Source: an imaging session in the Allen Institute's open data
# Two populations take turns in motor cortex while a mouse earns water with one neuron

For fifteen minutes, the upper layer of this mouse's motor cortex did one thing over and over. Cells across the field rose together for about two seconds and fell back. One of them controlled a water spout, and these surges earned a reward about every ten seconds.

Twice during the task, another population took over. About thirty cells that were quiet in ordinary trials switched on and stayed on, and the surges faded. After the first interruption the surges came back with a few cells playing a much larger part, and earned water at the same rate as before. After the second, the mouse all but stopped working.

The session held one more surprise. Light aimed at a single neuron usually dimmed its neighbours slightly, yet one cell was excited from sixteen different sites. All of this comes from one session in one mouse, with no measure of body movement or pupil size available.

## The circuit and the experiment

Layer 2/3 of primary motor cortex combines input from sensory cortex, frontal cortex and thalamus, and drives the deeper cells that send commands toward the body. Its excitatory pyramidal cells connect sparsely with one another and densely with local inhibitory interneurons. A pyramidal cell can therefore excite a few partners directly while inhibiting many more indirectly.

The mouse was a six-month-old male in his sixth session of a brain–computer interface task. His excitatory neurons made the calcium indicator jGCaMP8s, which brightens when a cell fires. A plane 150 µm deep and roughly 830 by 420 µm was imaged 58 times a second. It held 266 compact, active cell bodies, and about a thousand silent structures with no clear activity of their own. Activity is given here in standard deviations (SD) of each cell's own signal across rest and task. Distances use a scale inferred from cell size; the logged scale would double them.

One cell, the conditioned neuron, moved a motorised spout toward the mouth whenever it brightened. After a sound cue the mouse had ten seconds to bring the spout within reach, and succeeded on 88 of 103 trials. The spout followed this cell more closely than any other, with a delay of 0.55 s, matching the delay reported for this system (Daie and colleagues, 2026 preprint).

Rest periods flanked the task. Before and after those, 92 ms laser pulses were aimed at 50 cells, one at a time, to fire them through the light-gated channel ChRmine.

## The conditioned neuron rides a field-wide surge

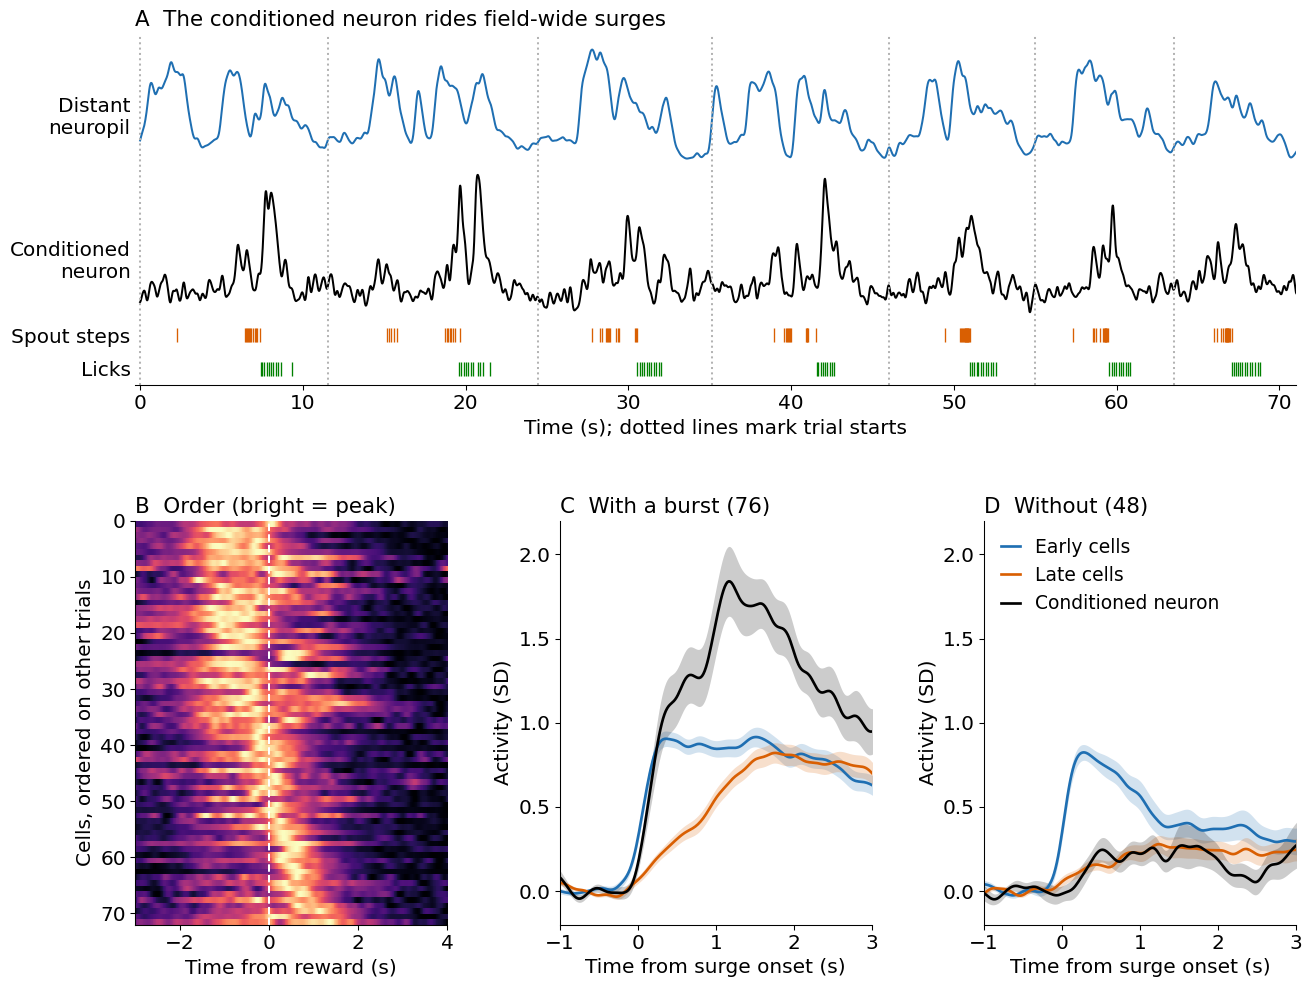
The conditioned neuron rarely acted alone (panel A). The neuropil, the mesh of axons and dendrites between cell bodies, brightened by about a quarter in surges that typically lasted 2.2 s. Surges came 3 times a minute in the preceding rest and 11 times a minute while the mouse worked. They filled 47% of the time in which the spout could be driven, but accounted for 93% of its steps.

Of the 266 cells, 151 were brighter around reward than chance allows. Some of that is glow from the neuropil, but a third or more of all cells still qualified when required to brighten proportionally more than their surroundings. I call the 72 with the largest responses, a size silent structures almost never reached, surge cells. They were spread across the field, and the conditioned neuron's best-correlated partner lay about 670 µm away.

Cells more than 200 µm from the conditioned neuron predicted 40% of its fluctuations in held-out stretches of the task, or 38% with stricter removal of neuropil. This partnership existed before the day's training. A prediction built only from the preceding rest still followed the cell through the task, with a correlation of 0.52.

The likely mechanism is a broad input that the mouse could already summon, probably one that accompanies a body movement. A rise in arousal could contribute too, and so could licking. Licks registered only on contact, and the tongue typically met the spout within a tenth of a second of its arrival, so the mouse was probably already licking at the air.

## Surges start alike and then diverge

Most cells joined a surge almost together, and a minority followed later. The middle 80% of surge cells reached half their peak between 0.09 and 0.95 s after onset, but four in five had done so by 0.35 s. The conditioned neuron came at about 0.3 s, behind 46 of the 72. The order held between alternate surges (rank correlation 0.61), and the cells also peaked in a repeatable order around reward (panel B above). Timing showed no clear gradient along the length of the field, so this is unlikely to be a travelling wave.

Only 99 of 166 surges included a burst in the conditioned neuron. The earliest cells gave little hint of which ones would, partly because only large rises count as surges. In the first half second of surges that rose from quiet, they gained 0.76 SD when a burst occurred and 0.74 SD when none did (panels C and D). The late cells differed threefold, reaching 0.74 against 0.25 SD in the following second or two. Surges with a burst lasted 3.2 s, and those without lasted 1.3 s.

That difference went with success. The late cells reached about 0.9 SD when a burst won water, but under 0.1 SD in 14 surges whose weaker bursts did not. They peaked close to the moment of reward, whether it came early or late in the surge. One reading is that early cells mark the start of any attempt, while late cells follow the approaching spout and the licking it invites.

The start of a trial raised activity in 55 cells and launched a surge on 38% of trials, against 14% by chance. The conditioned neuron itself barely responded. This activity began about 0.3 s before the logged sound cue, so its trigger was probably the spout pulling back.

## Success came without a stronger conditioned neuron

Across many mice, the conditioned neuron typically increases its activity within tens of trials, and more than its neighbours do (Daie and colleagues). This cell did not. Its bursts were somewhat more frequent in the task than in the preceding rest, 7.2 against 5.0 a minute. Yet its response around reward was 1.8 SD in trials 1–22, 1.7 SD in trials 23–54 and 1.1 SD in trials 57–95, with part of that last fall probably due to brain motion. Its average activity above baseline over whole trials did not grow either. The share of surges that recruited it stayed near 60%.

Reliability may have improved early: three misses in the first twelve trials were followed by 38 straight successes, though occasional misses then returned. Rewards came at 5.9, 5.9 and 5.8 a minute in the same three blocks.

The cell's resting brightness did rise by 22% around trial 23, which could pass for learning. But it had dimmed by about a quarter as the task began, and silent structures across the image changed at both moments, so small shifts of focus are the better explanation. The spout also became less responsive to a given brightness from trial 23 on. If the threshold was raised by hand, steady performance could hide some improvement.

My interpretation is that this experienced mouse already had an action that worked, and mostly just repeated it.

## A second population takes over for up to two minutes

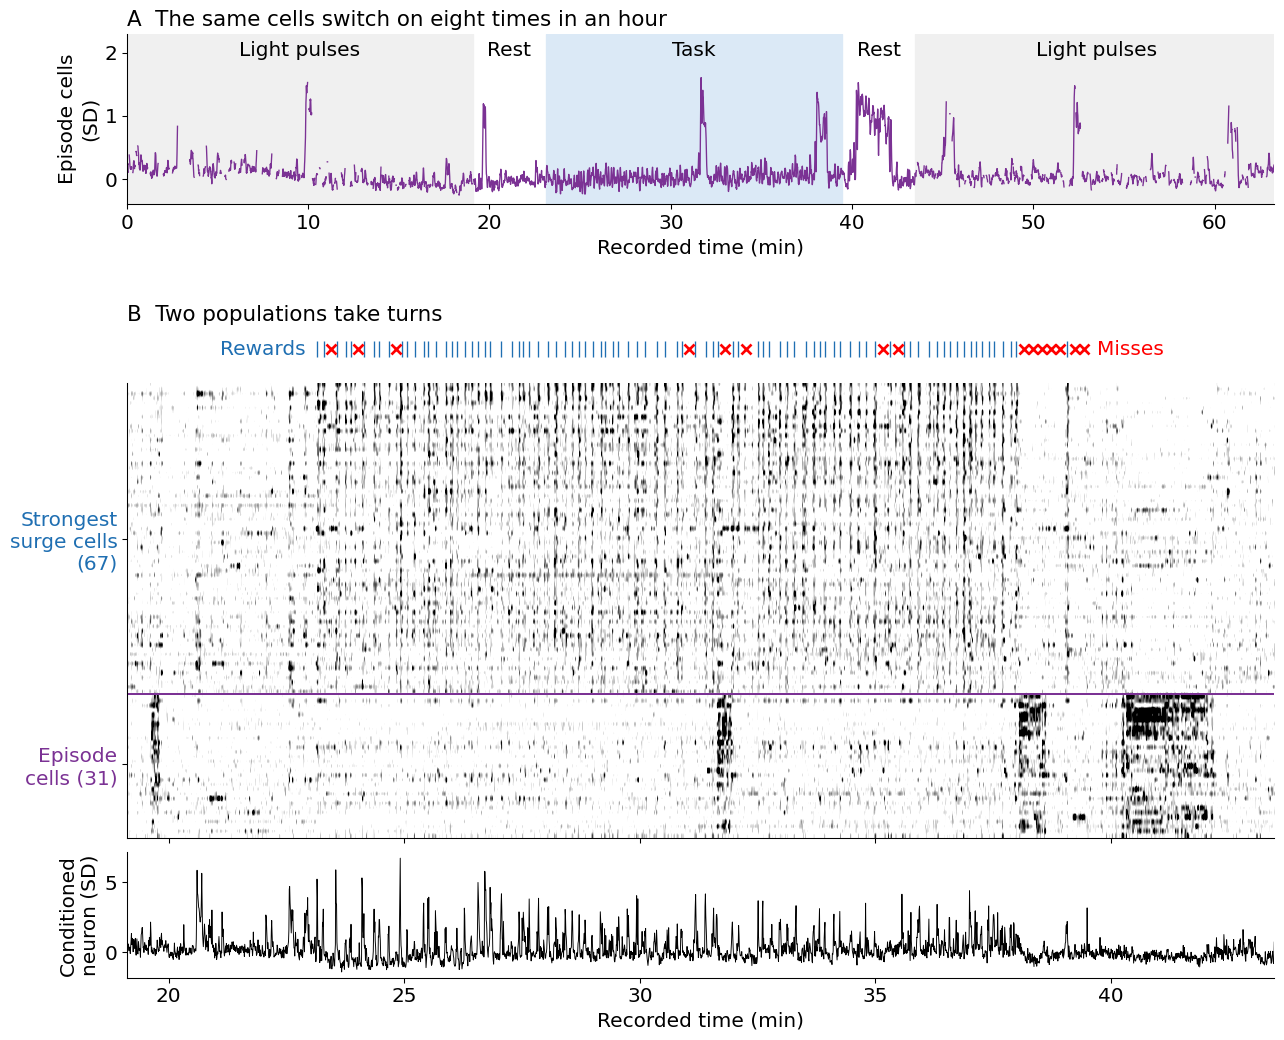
A set of 31 cells, 12% of those recorded, switched on together at least eight times in 63 minutes of recording (panel A; gaps are detector dropouts). These episodes lasted from 10 to 116 s and began 2 to 12 recorded minutes apart. They occurred during rest, during the task and during laser stimulation, so no part of the protocol was needed to evoke them.

The pattern was much the same each time. The cells were identified from the two episodes at rest, and the other six matched that pattern with correlations of 0.45 to 0.77. No ordinary stretch of the task exceeded 0.02. Episodes also had parts: a partly separate group of cells was active just before most of them.

Two episodes, together lasting under a minute, fell within the task (panel B, which shows the five cells belonging to both populations as episode cells). The episode cells rose from 0.02 to 1.0 SD above their usual level. Surge cells fell from 0.25 SD to zero, and the conditioned neuron dropped slightly below its usual level. One trial was rewarded just as the first episode opened. All four trials that began with an episode well under way were missed, three of them in the second.

That second episode marked the end of steady work. The mouse had won 87 of the first 95 trials and won only one of the last eight. The misses outlasted the episode, however, so it may have been a sign of fading thirst as much as a cause of failure.

Brain motion is unlikely to explain the pattern, although the image did shift somewhat during episodes. In the task, episode cells brightened by a median of 11%, and by up to 67%, while the neuropil around them and most other cells dimmed slightly. The same contrast argues against general arousal. Episode cells were not clustered, and typically lay only 30 µm from a surge cell.

My guess is that the mouse was grooming, which comes in spontaneous bouts with distinct phases and would displace other uses of the forelimbs. Face video from the task, recorded but not available here, could test that. Taking turns does not prove that the two populations inhibit each other, since surge cells fell only to about their resting level. Two actions drawing on different, intermingled sets of cells would look just like this.

## The surge returns with a few cells changed

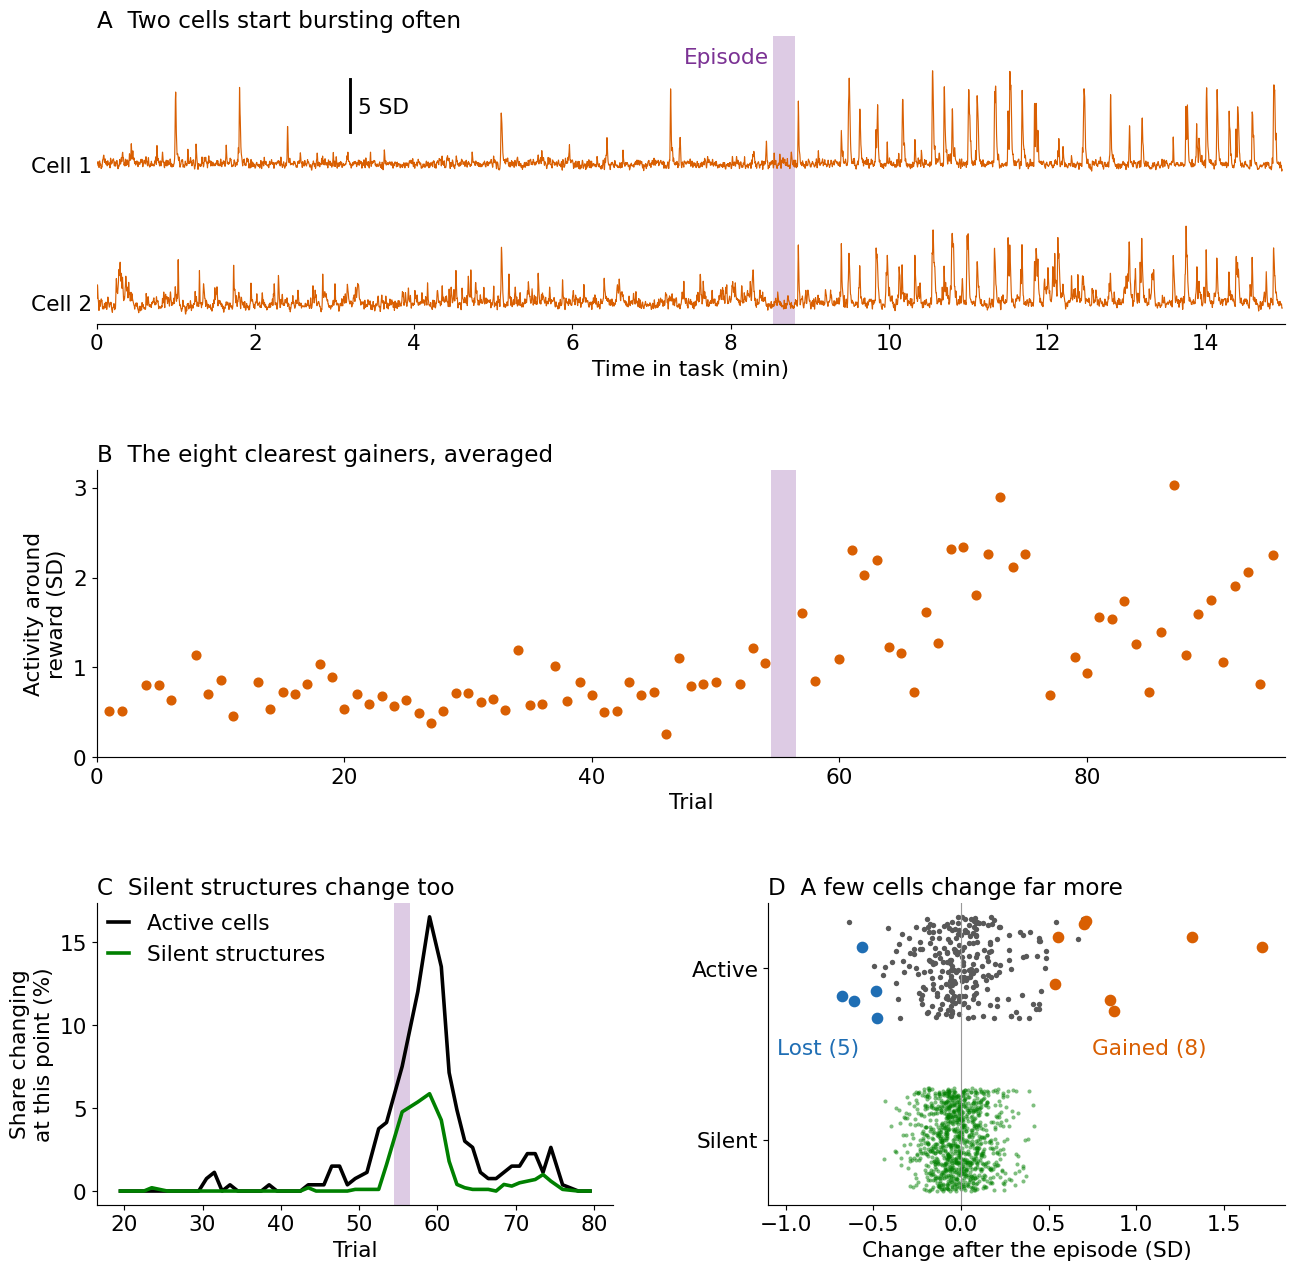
The first episode in the task lasted 17 s and spanned trials 55 and 56. Within about five trials, two cells that had burst only occasionally were bursting often, and they kept this up until the mouse stopped working (panel A). Their responses around reward roughly tripled and quintupled. The eight clearest gainers together rose from 0.7 to 1.6 SD (panel B).

On the surface the change was much wider. Comparing all trials before and after, about a fifth of the cells responded differently around reward. The pattern across cells correlated at 0.80 between neighbouring blocks of trials before the episode, at 0.85 between blocks after it, and at only 0.58 across it.

But about a fifth of the silent structures also changed their brightness around reward. Their change came at the same point in the task, as a sliding comparison of sixteen rewards with the next sixteen shows (panel C). It was concentrated at the same end of the field, where the conditioned neuron lay. The brain probably moved differently during surges from then on, and many of the smaller changes in cells cannot be told apart from that motion.

Thirteen cells, about 5%, changed more than any silent structure even after allowing for local motion (panel D). These were the eight gainers and five cells that lost activity, less abruptly. The conditioned neuron was not among them.

Licking changed little, at about ten licks per reward, and the reward rate stayed the same. The median wait for reward was 3.4 s afterwards, shorter than the 5.5 s of trials 23–54 but no better than the 3.3 s of the opening block.

The simplest mechanism is that the mouse settled into a new posture and made a slightly different movement from then on. That would both recruit different cells and displace the brain differently. Rapid synaptic change is possible, but is not needed to explain the result. With only one such event, the link to the episode could be coincidence. Even so, a comparison of early and late trials alone could have passed it off as learning.

## Light aimed at one cell suppresses its neighbourhood

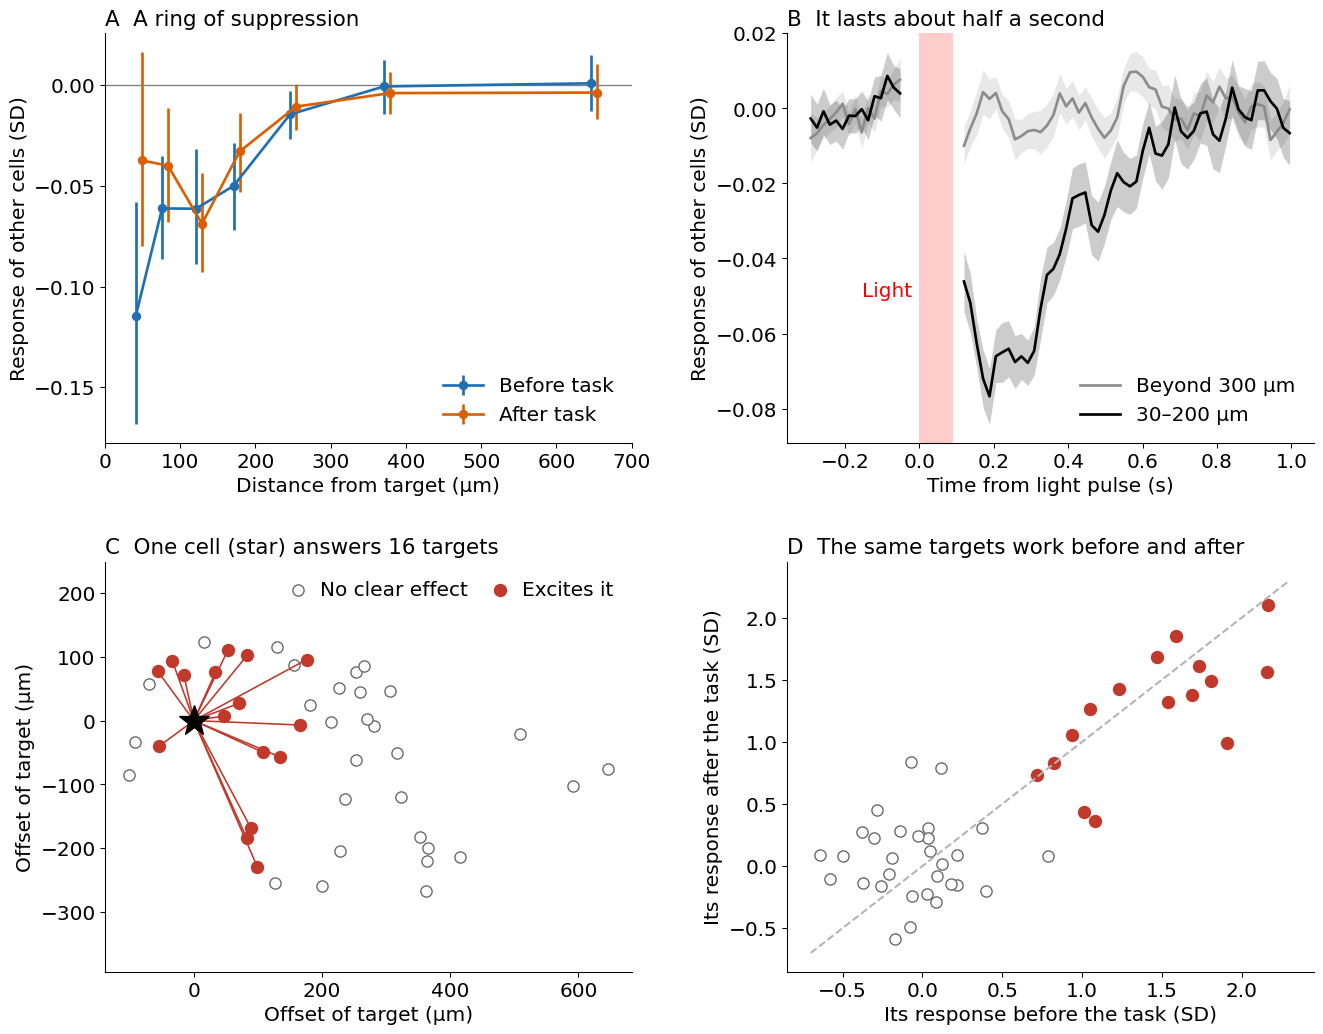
Laser pulses clearly drove 39 of the 44 targets that could be assessed, roughly doubling their brightness. A few stayed bright for minutes, which suggests overload. Cells within 30 µm also brightened, probably from stray light. Beyond that, the average effect was suppression (panel A).

Cells 30 to 200 µm away fell by 0.055 SD (95% interval 0.044 to 0.066), a dip of about 1.3% in raw brightness. The effect was small but very consistent: 37 of the 39 targets suppressed their surroundings. It was deepest 0.2 to 0.3 s after the pulse began and had largely gone by 0.6 s (panel B). Beyond 300 µm nothing was detectable. From 60 µm outward the dip was present with or without correction for neuropil; closer in, it depended on that correction.

Suppression measured 0.062 SD before the task and 0.046 SD after it. That difference is within the noise, and the targets' own responses also weakened by 18% as the image dimmed. The conditioned neuron was never a target and had few targets nearby, so changes in its own connections could not be tested.

The probable route runs through interneurons. Single-cell stimulation produces a narrow excited centre and a suppressed surround in auditory and parietal cortex too (Khoury, Ferrone and Runyan, 2025). In somatosensory cortex, one pyramidal spike can fire parvalbumin interneurons and so inhibit nearby pyramidal cells (Jouhanneau, Kremkow and Poulet, 2018).

One result cautions against crediting the target alone. Suppression did not scale with the target's response, and five sites with little visible response still suppressed their surroundings. The light may also have fired cells above or below the plane.

This reach matters for the surges. A cell's measurable influence ended within 300 µm and was mostly negative, yet cells more than twice that far apart rose together. That fits shared outside input as their source, although many cells firing together during the task could reach farther than one cell does at rest.

## One cell answers sixteen targets

One cell, no brighter than the neuropil around it, broke the rule (panels C and D above). It was excited by 16 of the 25 testable sites within 250 µm, the nearest of them 47 µm away, and by none of the 21 farther off. No other cell answered more than three sites at such distances.

Its responses averaged about 1.3 SD, a 24% brightening, while its neuropil and its twelve nearest neighbours stayed flat. They were also selective. Some sites about 90 µm away did nothing, while one nearly 250 µm away worked well. The same sites were effective before and after the task, with a correlation of 0.84.

Such convergence would be extraordinary for a pyramidal cell and more plausible, though still high, for an interneuron. Jouhanneau and colleagues found that pyramidal cells contacted about 7% of neighbouring pyramidal cells, but about 44% of nearby parvalbumin and somatostatin interneurons. Somatostatin cells respond especially well to trains of spikes, which these pulses probably evoked. My guess is that this cell is an interneuron carrying a little indicator despite the excitatory labelling. If so, it shows the middle step of the suppression.

The evidence is incomplete. The cell's type is unknown, and its response barely tracked the target's from pulse to pulse (correlation 0.1 or less). Sites that excited it caused no more suppression than other sites. Light striking the cell's own branches could also produce a selective, stable map, although the channel was engineered to stay near the cell body.

## What the session suggests

In this mouse, the neuron that earned the water was one member of a large, existing pattern. Its activity depended on whether the cortex was surging, resting or in an episode. A few cells could change their part in the pattern within about a minute at no cost in reward, while the local influences that could be measured stayed much the same over the hour. Daie and colleagues do find that learning alters local connections from one day to the next, and these 50 targets could easily miss such changes. For this session, my best guess is that the animal's choice of action, delivered through long-range inputs, decided which cells were active, with local inhibition as a steady background.

